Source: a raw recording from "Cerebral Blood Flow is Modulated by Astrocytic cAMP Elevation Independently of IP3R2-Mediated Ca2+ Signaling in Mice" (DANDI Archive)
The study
Astrocytes wrap the brain's blood vessels. The authors express bPAC, a bacterial enzyme that makes cAMP under blue light, in mouse cortical astrocytes by AAV. They ask whether a rise in astrocyte cAMP changes vessel diameter, and whether this needs calcium release through the IP3 receptor type 2 (IP3R2).

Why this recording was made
It is one of many in the collection, which also includes wild-type mice, startle and whisker stimulation for comparison; it was not chosen for what it shows. An awake female IP3R2-knockout mouse, 14 weeks old, receives one blue-light pulse at 18.9-19.9 s; an even flash then is light leaking into the camera. Somatosensory cortex is seen from above with a one-photon macroscope. Left: fluorescence of Pink Flamindo in astrocytes, which brightens as cAMP rises; vessels are dark and single cells are not resolved. Right: smoothed change from the first 18 s (mid-grey none, white brighter, black dimmer; ±15.2%). Blood volume, movement and bleaching also alter brightness; motion and bleaching are uncorrected. The clip is an excerpt, 0-119.2 s, 150 frames 0.8 s apart, each averaging four raw frames. Scale not recorded; the view may be rotated or mirrored.

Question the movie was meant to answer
Without IP3R2, does brightness over the tissue or the vessels change after the blue-light pulse, and if so when, where and in which direction?

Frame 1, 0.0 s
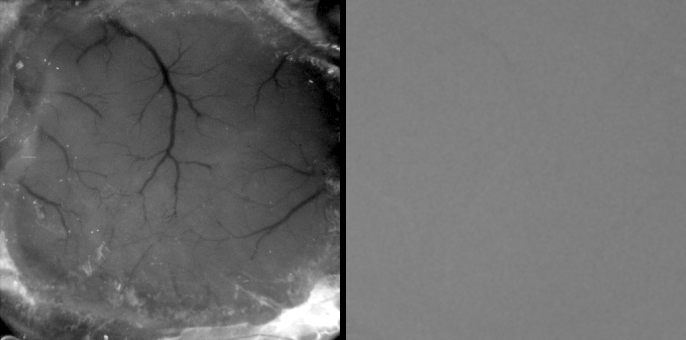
The astrocytes of this awake mouse's somatosensory cortex are at rest, about 19 s before the light pulse. Their Pink Flamindo gives the diffuse glow of the tissue, a blend of many unresolved cells. The surface vessels branch through it as dark trees because blood absorbs light and carries no sensor; shape alone does not securely tell arteries from veins here.

Astrocyte endfeet ensheathe brain vessels, placing these cells between neurons and the smooth muscle and pericytes that set vessel calibre. Astrocytes normally make cAMP when receptors such as those for noradrenaline activate their adenylyl cyclases. Here bPAC bypasses the receptors, so blue light should raise cAMP directly. In other work, IP3R2 is the main route for calcium release from astrocyte stores, and its loss removes most large somatic calcium signals while some smaller ones remain. A vascular response in this knockout would therefore argue that cAMP can act without that release.

The change map is almost uniformly mid-grey, so sensor signal and blood volume sit close to their pre-pulse average. A very faint darker trace along the upper trunk of the central vessel probably reflects slight movement or a small spontaneous difference in calibre. Uniform brightness shows stability, not how much cAMP the cells contain.

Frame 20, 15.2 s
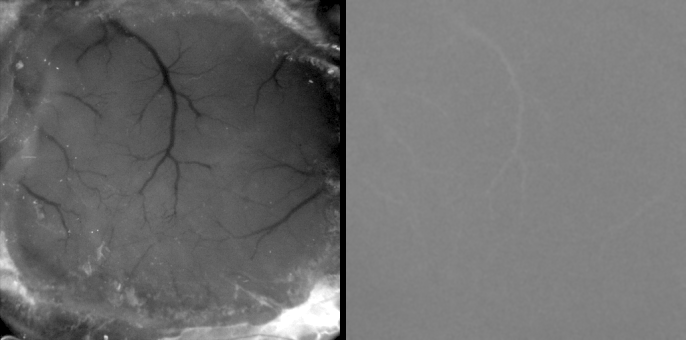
The vessels fluctuate spontaneously while the astrocytes still await the light. For most of this interval the cortex stays within about 1% of its average, and the vessels show only faint, passing dark traces. By 15.2 s the central trunk, its lower branches and several vessels to either side have brightened together by about 1%, roughly twice as much as the tissue between them.

This comes almost 4 s before the pulse, so light-driven bPAC cannot be the cause. Less blood absorbing light, as in a slight constriction, would brighten vessels this way. Awake cortical arteries are known to oscillate in calibre and to respond to arousal and movement. The brightening lacks an obvious paired dark edge, which argues against a simple sideways shift, but a focus change remains possible, and calibre itself is not visibly altered. Endfoot cAMP cannot be separated from blood here.

Any later response must exceed this spontaneous variation to be credited to the pulse.

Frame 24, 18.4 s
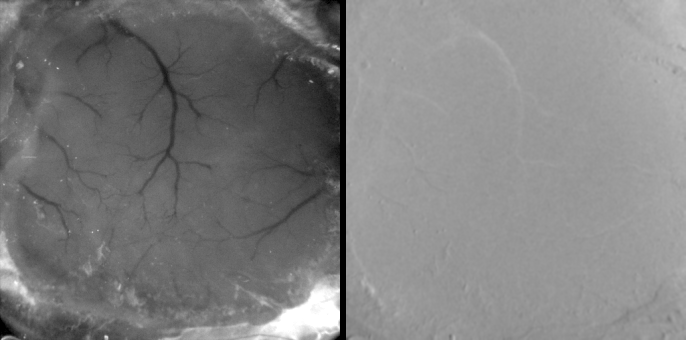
The pre-pulse vessel fluctuation peaks and then partly subsides, while the cortex moves slightly. At 16.0 s the central vessel, its branches and neighbouring vessels are brightest and the tissue is about 2% above average. Both then fall back, and by 18.4 s the vessel traces are fainter and patchier. A shared, short-lived drop in blood volume, probably tied to arousal or movement, would fit, though calibre does not visibly change.

By 18.4 s the whole cortex has brightened by roughly 3-4%, most toward the upper right, and small paired light and dark marks outline debris and the window margin. Those pairs show a small shift of the brain, so motion may contribute to the vessel signals too.

This frame averages about 0.8 s and may include the first light leak at 18.9 s. The even brightening therefore cannot be read as cAMP; bPAC has had almost no time to make any. It also means the baseline is unsettled just as the stimulus arrives.

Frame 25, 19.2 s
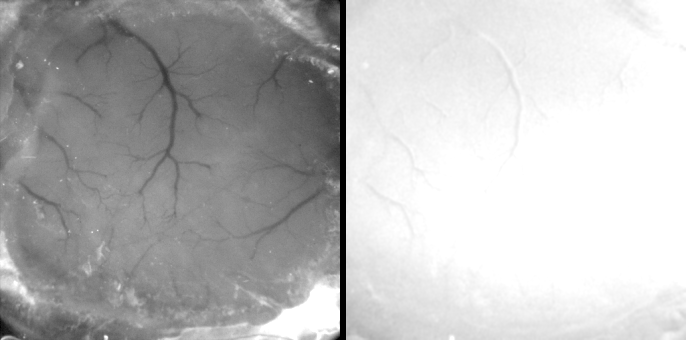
The blue pulse now reaches the astrocytes, so bPAC should be switching on, but its product cannot be read yet. Its flavin absorbs blue light and the enzyme begins converting ATP to cAMP; in other work this starts quickly, with cAMP building over seconds.

The whole cortex jumps within one frame, and the tissue below and beside the central vessel's lower branches goes past the map's +15% limit. Leaked stimulus light explains a jump this abrupt and broad, and supports a leak contribution at 18.4 s. The rise is weaker toward the left and the window margin, perhaps because the beam is uneven, though dimmer tissue also shows a larger fractional gain from the same added light. It therefore only hints at where bPAC is driven hardest.

The central vessel and some to its left show light and dark edges. Movement, or blood absorbing the extra light, could produce these; vessel calibre does not visibly change, so no vascular response is established.

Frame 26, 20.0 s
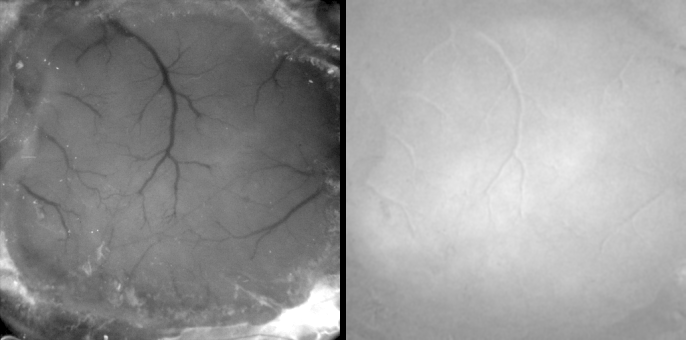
The astrocytes are at the end of the pulse, and the cortex stays brighter than baseline now that the flash has mostly gone. Much of the tissue sits roughly 8-12% up, strongest on both sides of the central vessel's lower branches and weaker at the margins. This is not a scaled-down flash: the lower right, driven past the map's limit at 19.2 s, has fallen further than the lower left. So a second component contributes.

Early cAMP from bPAC is one candidate. Another is blue light acting on the sensor itself, since the related mApple-based sensor R-GECO1 brightens under blue light without its ligand, though with a half-life below 1 s (PMC3586699). Pink Flamindo without bPAC brightened little under blue light in HeLa cells (PMC5544736), which favours cAMP. Persistence and further growth would strengthen that reading.

The vessels carry adjoining light and dark edges, on the central tree and the lower-right vessel alike, which indicates slight movement. Averaged across their width, the upper trunk is slightly lighter than nearby tissue but the lower branches are slightly darker, so neither constriction nor dilation is established.

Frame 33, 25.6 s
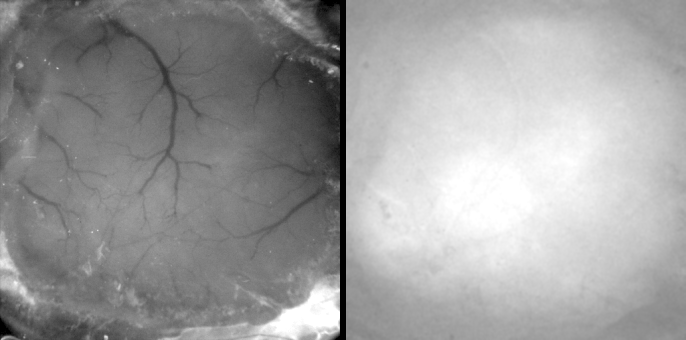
The astrocytes now show the persistence and growth expected if cAMP is building up. The flash is over, yet tissue brightness climbs until about 22 s, changes little to 24.8 s, then rises again by 25.6 s, when the patch around and below the central vessel's lower branches reaches the map's +15% limit. In oocytes bPAC activity decays with a time constant near 10 s after light (PMC8522238), so continued synthesis could outpace breakdown by phosphodiesterases. A rapidly decaying sensor artefact fits poorly as the sole cause. The weaker margins may reflect less blue light or lower bPAC or sensor expression.

The vessels follow a different course: the central tree darkens relative to tissue at 22.4-23.2 s, by about 1%, deeper than any darkening before the pulse, then recovers to blend in by 25.6 s. At 23.2 s thin vessels converging below and to the left of the tree darken too. Extra blood could explain this. So could optics: light without sensor signal mixed into the vessels would make them gain less than brightening tissue. Calibre changes by no more than about 3%, so dilation is not established. The lower-left vessel is already lighter than its surroundings at 25.6 s, unlike the rest.

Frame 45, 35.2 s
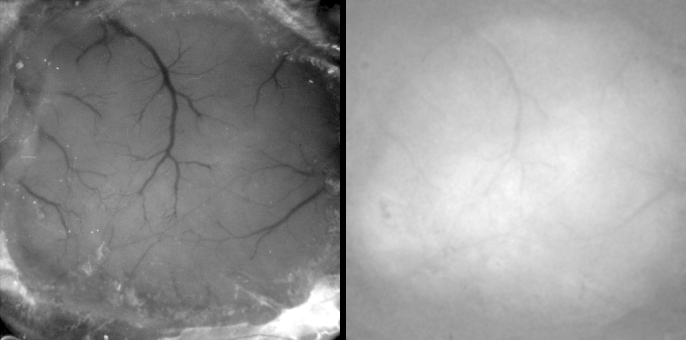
The astrocyte sensor signal stays high about 15 s after the pulse, consistent with lasting cAMP elevation, but it no longer climbs steadily. Tissue brightness eases slightly until 28.8 s, rises again so that a broader area around the central vessel's lower branches passes the map's limit at 32.0 s, then falls by 35.2 s to about 13% there, below its 25.6 s level.

The brain shifts at 30.4 s, the largest movement of the interval: the vessels carry a light edge on one side and a dark edge on the other, with almost no net change. The vessels then darken abruptly at 32.8 s, the central tree by more than 1% against nearby tissue, just as the tissue dims, and they stay darker through 35.2 s. Such a rapid surge and fall is more likely blood volume plus motion than cAMP made and destroyed. Probably the animal moved or became aroused, and blood volume then rose, dimming tissue and vessels together.

A delayed cAMP-driven dilation without IP3R2 remains possible, but no consistent widening is measurable and the movement confounds its timing. Falling cAMP or bleaching may also contribute to the dimming.

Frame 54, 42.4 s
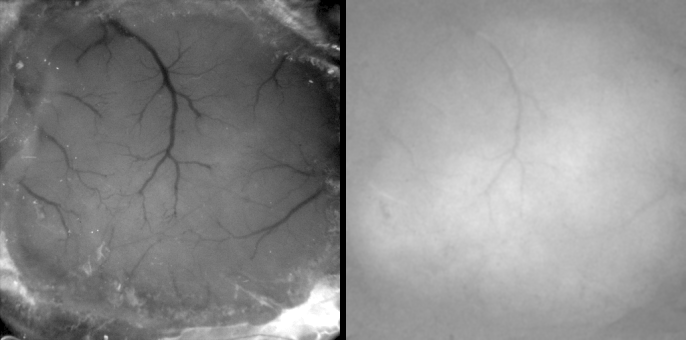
The astrocytes' sensor signal is now slowly declining, though it remains clearly above baseline more than 20 s after the pulse. Around the central vessel's lower branches it falls from about 13% to between 10 and 11%, and the upper-left cortex drops further, to about 4-6%. This would fit phosphodiesterases beginning to outpace bPAC, which in other work shuts off over tens of seconds in the dark. Bleaching and rising blood volume could also contribute.

The vessels fluctuate around a slightly dark average: the central tree darkens to about 1% below nearby tissue at 39.2 s, nearly blends in at 40.0 s, then darkens as far again at 42.4 s. The tissue dips at 39.2 s and partly rebounds with it. Spontaneous blood-volume swings, with slight movement, probably produce the individual phases. Their centre, however, lies below the pre-pulse level, as it has since about 22 s. A modest sustained rise in blood volume could cause that, but so could light without sensor signal mixed into the vessels, which lets them gain less than the bright tissue. Calibre shows no clear change. The lower-left vessel again stands out light at 40.0 s.

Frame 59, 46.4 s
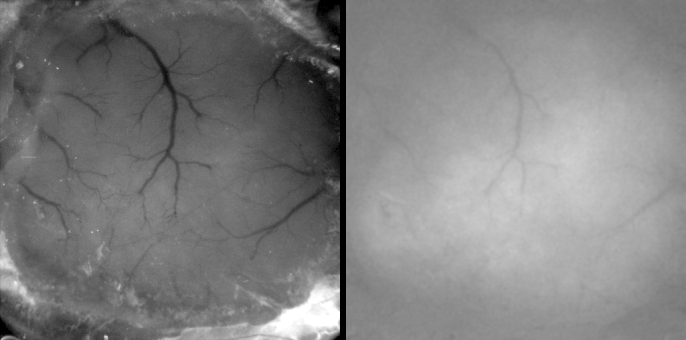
The vessels keep oscillating, and no progressive dilation builds up. The central tree almost blends into the tissue by 43.2-44.0 s, then darkens progressively to 46.4 s, joined by vessels to the left and at lower right. Two dark phases about 4 s apart suggest recurrent blood-volume swings, perhaps vasomotion or arousal-linked changes in tone. Paired edges along the vessels are not obvious, so a sideways shift is unlikely to explain the darkening, but calibre still does not visibly change. The light phases only bring the tree back to about its pre-pulse contrast, while the dark phases go well below it. The average therefore stays on the dark side, which could mean a little extra blood or simply that vessels gain less sensor light than tissue.

The astrocyte sensor signal stays above baseline but dims across the cortex as the vessels darken. Tissue around the lower branches brightens slightly at 44.0 s, then falls to roughly 8% by 46.4 s, with the upper left nearer 3%. More blood absorbing light probably accounts for part of this quick drop, on top of a slower decline in cAMP or bleaching. The latest vessel darkening resembles the previous swing.

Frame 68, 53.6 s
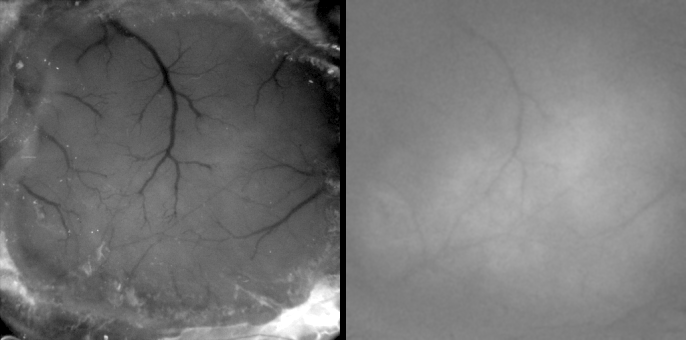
The vessels keep swinging in tone, and the 46.4 s darkening does not deepen into a sustained dilation: the central tree partly recovers by 47.2-48.0 s, darkens weakly at 48.8 s, and is back at its pre-pulse contrast by 50.4-51.2 s. The swings are less regular than a steady 4 s rhythm. The lower-left vessel stands out light at 50.4 s, ahead of the rest of the network.

From 52.8 to 53.6 s the vessels darken again, and thin vessels that converge below and to the left of the central tree now stand out, together with the lower-right vessel. The same set darkened with the tree at 23.2 s, so this is a recurring pattern of the network rather than a new, delayed response. The thin vessels show one frame after the tree begins to darken, as small veins filling with blood might, though a slight change in focus is possible and calibre does not clearly change.

The astrocyte signal partly recovers at 48.0 s, then falls by 53.6 s to perhaps 4-6% around and beside the lower branches and close to baseline in the upper left. Added blood probably deepens this last drop, over a slower cAMP decline or bleaching.

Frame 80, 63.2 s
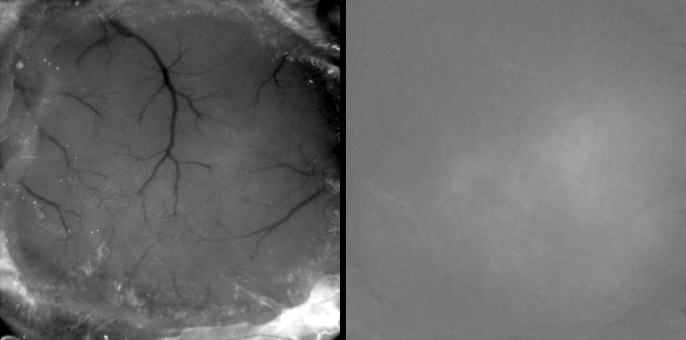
The vessels relax out of the 53.6 s swing quickly. By 55.2-56.0 s the central tree and the thin converging vessels lose their darkness and the upper trunk turns light, while the tissue rebounds by about 2%. From here the tree's swings centre on its pre-pulse contrast, no longer below it. At 60.0-61.6 s one vessel at the lower left stands out light, joined by the central trunk at 61.6 s, but both nearly blend in by 63.2 s. The lower-left vessel rises and falls with the others, yet on top of a lasting lightness: its dark band is about 8% narrower than before the pulse and absorbs less light. Debris around it has moved no more than the rest of the cortex, so local constriction is the likelier reading. The main trunks show no comparable narrowing.

The astrocyte signal declines across the cortex, apart from rebounds at 56.0 and 61.6 s. About 3-4% remains to the right of the lower central trunk and only 1-2% around its lower branches, while the upper left is at or just below baseline. Because surface vessels are no longer dark, added blood within them explains this poorly. Phosphodiesterases clearing cAMP as bPAC shuts off would fit, but the sub-baseline areas suggest bleaching or deeper blood volume contributes too.

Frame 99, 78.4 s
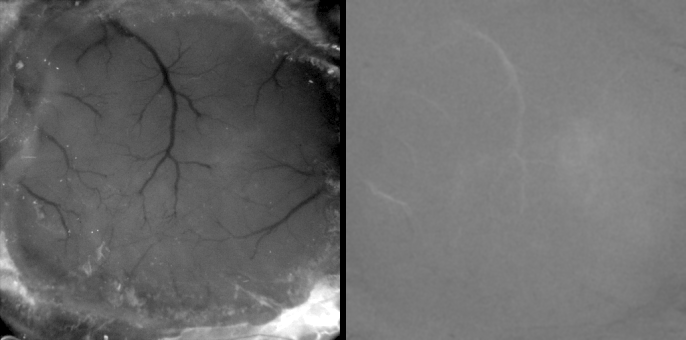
The astrocytes' light-evoked signal is fading toward baseline almost a minute after the pulse, fitting cAMP clearance once bPAC has shut off. The remaining raised area, to the right of the lower central trunk, shrinks and weakens from roughly 3% to 1-2%, while tissue around the lower branches has already crossed baseline by about 70 s. The whole cortex also swings with the vessels: it rises by about 1% at 68.8 s, drops by roughly 2% at 70.4 s, and rises again at 76.8 s. The upper left moves between about 1% above and 1.5% below baseline. Bleaching cannot reverse like that, so changing blood volume or focus produces these swings, although bleaching may still add to the slow decline.

The vessels are again more often light than dark. The central tree lightens at 68.0-68.8 s, its lower trunk turns faintly dark at 70.4 s, then the tree lightens again through 76.8-78.4 s, along with vessels to its left. The lower-left vessel stays at least faintly light throughout and remains about 9% narrower than before the pulse. Less blood, as in slight constriction, would explain this, but similar lightening preceded the pulse, and calibre elsewhere does not clearly change. These late swings give no support to a sustained cAMP-driven dilation.

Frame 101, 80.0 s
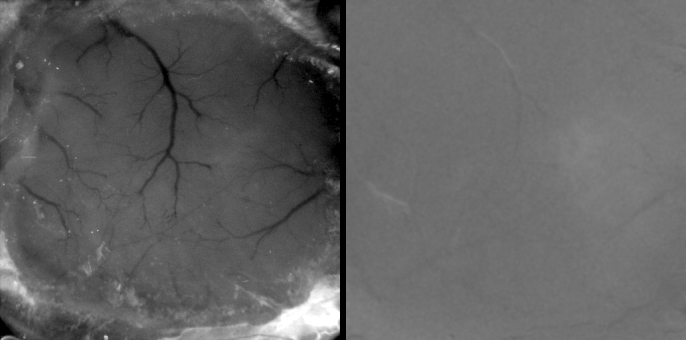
The vessels reverse tone within two frames, and the tissue dims with them. The central tree loses its lightness by 79.2 s, and at 80.0 s its middle trunk and right-hand branches are faintly dark, as is the lower-right vessel. Returning blood after a brief constriction would explain this, though calibre does not visibly change over so short a time. The upper trunk keeps only a thin light line, perhaps an edge left by slight movement. The lower-left vessel loses half its lightness with the others at 79.2 s and regains it by 80.0 s, so it shares the common swing on top of its own lasting lightness.

The cortex falls by roughly 2% in 1.6 s, leaving the upper left about 2% below baseline, so its recovery at 78.4 s was only transient. This is too quick and widespread to be mainly bleaching or cAMP clearance; blood deeper in the tissue probably absorbs more light. The area to the right of the lower trunk dims too, to about baseline, but stays nearly 2% brighter than its surroundings, which could be a trace of remaining cAMP or uneven blood volume.

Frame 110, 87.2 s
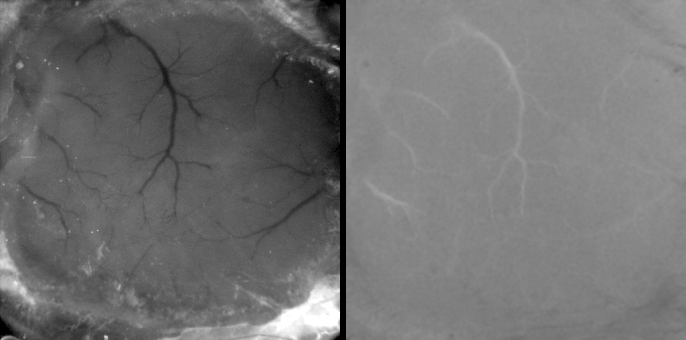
The vessels go through two quick swings toward less blood, the second wider and stronger. The central tree and the vessels to its left lighten by 81.6 s, nearly blend in by 84.8 s, then lighten again at 86.4-87.2 s, now with vessels on the right. Brief constrictions shared across the cortex, probably tied to arousal or vasomotion, would fit. Calibre does not visibly change within the swings, however, and paired marks at the window margin show slight movement. The lower-left vessel rises and falls with the others on top of its lasting lightness.

The tissue swings too, from about 2% below baseline at 84.8 s to about 1% above by 87.2 s. This rise is broad, and the former raised patch barely stands out, so renewed bPAC-driven cAMP is unlikely. Less deep blood or a focus change fits better. Arousal-released noradrenaline is a weak alternative, because in awake mice a brief startle raised no detectable astrocyte cAMP, while prolonged vigilance did (PMC6981284). A similar vessel-and-tissue brightening preceded the pulse.

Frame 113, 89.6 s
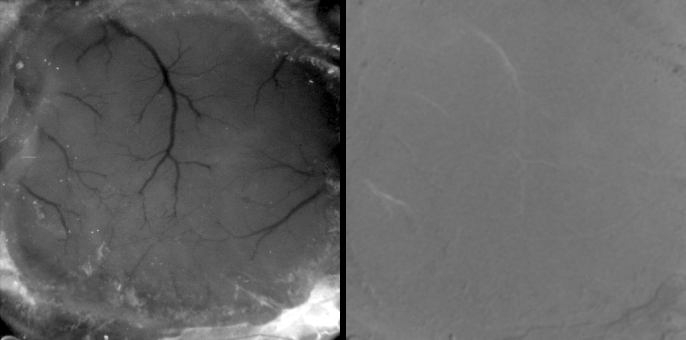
The vessels give up most of their second swing toward less blood within about 1.6 s, and the tissue dims after them. From 87.2 to 88.8 s, the lower central tree and the vessels to its left and right lose much of their lightness, while the cortex stays slightly above baseline. Most of the tissue's fall comes in the next frame, from perhaps 1% above baseline to 1-2% below by 89.6 s. Refilling surface vessels followed by more blood in the deeper tissue would fit that order. However, paired marks on debris and the lower window margin strengthen at 88.8 s, so brain movement or a focus change may contribute, and calibre does not visibly change.

The upper central trunk and lower-left vessel stay light, perhaps because their tone relaxes more slowly or their position has shifted slightly. The rapid reversal of the tissue rise further weakens renewed bPAC-driven cAMP as its cause, and no sustained dilation appears.

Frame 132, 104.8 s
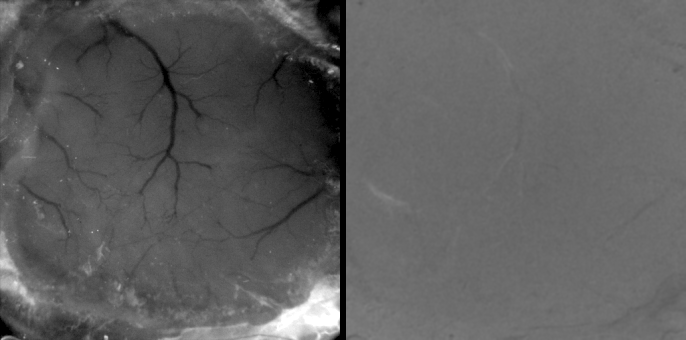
The vessels pass through three more swings toward less blood, then refill. The central tree lightens most at 91.2 s, again at about 95.2-96.0 s and at 100.0-100.8 s, with fading at 92.8 and 98.4 s, and has nearly blended in by 102.4 s. By 104.8 s parts of its middle trunk and the lower-right vessel are faintly dark. Repeated brief constrictions and relaxations, from vasomotion or arousal, would fit. However, adjoining light and dark lines along the trunk at 104.8 s suggest slight movement, and calibre does not visibly change from swing to swing. The lower-left vessel stays light throughout and is now about 12% narrower than before the pulse, which argues for a lasting local rise in tone rather than a change in position.

The tissue stays within about 1.5% of baseline at 91.2-97.6 s, dips to about 2% below at 98.4 s, recovers by 100.8 s, then falls to roughly 3% below by 104.8 s. More blood in the deeper tissue probably explains these drops, perhaps on top of slow bleaching. No raised patch remains beside the lower trunk, so the astrocytes' light-evoked cAMP signal is no longer detectable, although bleaching could hide a small remainder. The late refilling is too brief and weak to show a delayed dilation.

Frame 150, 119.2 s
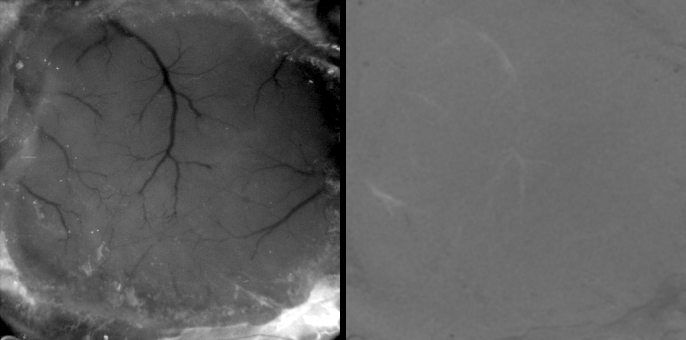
The vessels end the recording still swinging in tone, with no lasting dilation. The central tree and the vessels to its left lighten at 106.4 s, fade at 108.0 s, lighten again at 109.6 s, nearly blend in by 112.0 s, lighten more weakly at 114.4 s, fade at 116.0-116.8 s and partly lighten by 119.2 s. The tissue rises and falls with them, from perhaps 1% below baseline to about 3% below, so shared changes in blood volume, probably from vasomotion or arousal, fit best. The tree now averages slightly lighter than before the pulse, and the lower-left vessel stays light and about 11% narrower.

The astrocytes show no returning light-evoked signal: tissue right of the central trunk, the last area to fade, is now slightly dimmer than its surroundings, perhaps from bleaching or deeper blood.

Overall, without IP3R2 the tissue brightened after the pulse for about a minute, consistent with a transient cAMP rise. The vessels were on average slightly darker than tissue from about 22 to 54 s, then slightly lighter. That slow shift could be a small rise and fall in blood volume or only the vessels' weaker share of the sensor signal, and one recording cannot decide.

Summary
Astrocytes ensheathe cortical vessels, and here bPAC lets blue light make cAMP inside them without neurotransmitter receptors. Before the pulse, vessels and tissue already fluctuated, brightening together at 15.2-16.0 s. The pulse gave a flash of leaked light at 19.2 s. Afterwards the Pink Flamindo signal stayed high, climbed to about +15% around the central vessel's lower branches by 25.6 s, peaked slightly higher near 32 s just after a movement, then declined. It was about 8% there at 46.4 s, 1-2% at 63.2 s and at baseline by about 70 s. Lasting cAMP synthesis followed by phosphodiesterase clearance fits this course. Blue light acting on the sensor is a weak alternative, since Pink Flamindo without bPAC brightened little under blue light (PMC5544736); blood volume and bleaching may contribute. The vessels swung every few seconds between lighter and darker, probably from vasomotion or arousal plus slight movement. Beneath the swings the central tree averaged about 0.3-0.6% darker against tissue than before the pulse from 22 to 54 s, then became slightly lighter. Late swings moved the tissue too, and it ended about 2-2.5% below baseline.

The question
The movie answers partly. Over the tissue, yes: brightness rose after the pulse, clearly at 20.0 s once the flash had gone, peaked between about 25 and 32 s, and faded over roughly a minute. It was strongest around and beside the central vessel's lower branches. A cAMP rise without IP3R2 is the likeliest cause, but is not proven without a bPAC-free control. Over the vessels, the answer is ambiguous. Most were on average darker relative to tissue at 22-54 s, and lighter later. Extra blood would do this, but so would light without sensor signal in the vessels, which makes them gain less than the tissue. Trunk width changed by no more than about 3% in that window, without a consistent direction, so dilation is not shown. A second recording of this mouse and two recordings with IP3R2 intact show the same slow shift, so it is neither unique to this recording nor evidence that IP3R2 matters.

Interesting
First, the astrocyte signal faded unevenly: the upper left reached baseline by about 60 s and the lower branches by 70 s, while tissue right of the lower trunk stayed raised until about 80 s although it peaked lower. Brighter light, more bPAC or slower cAMP breakdown could explain this. The pattern is fairly secure, its cause is not. Map expression and light dose, and repeat with phosphodiesterase inhibition.

Second, the lower-left vessel turned light from about 25 s and stayed so, its dark band narrowing by about 8% at 60 s and 12% late on, while nearby debris moved no more than the rest of the cortex. Lasting local constriction is the likelier reading. Confidence is moderate for the narrowing and low for any link to the pulse, because the same mouse's second recording did not repeat it. Measure diameter and flow by two-photon line scans.

Third, tissue brightness tended to follow the surface vessels by about half a frame (0.4 s) throughout, most plainly at 88.8-89.6 s. Surface vessels may refill before the deeper bed. The lag is near the frame limit and not clear in every recording. Record haemoglobin absorption alongside a cAMP-insensitive red protein at higher speed, tracking pupil and locomotion.

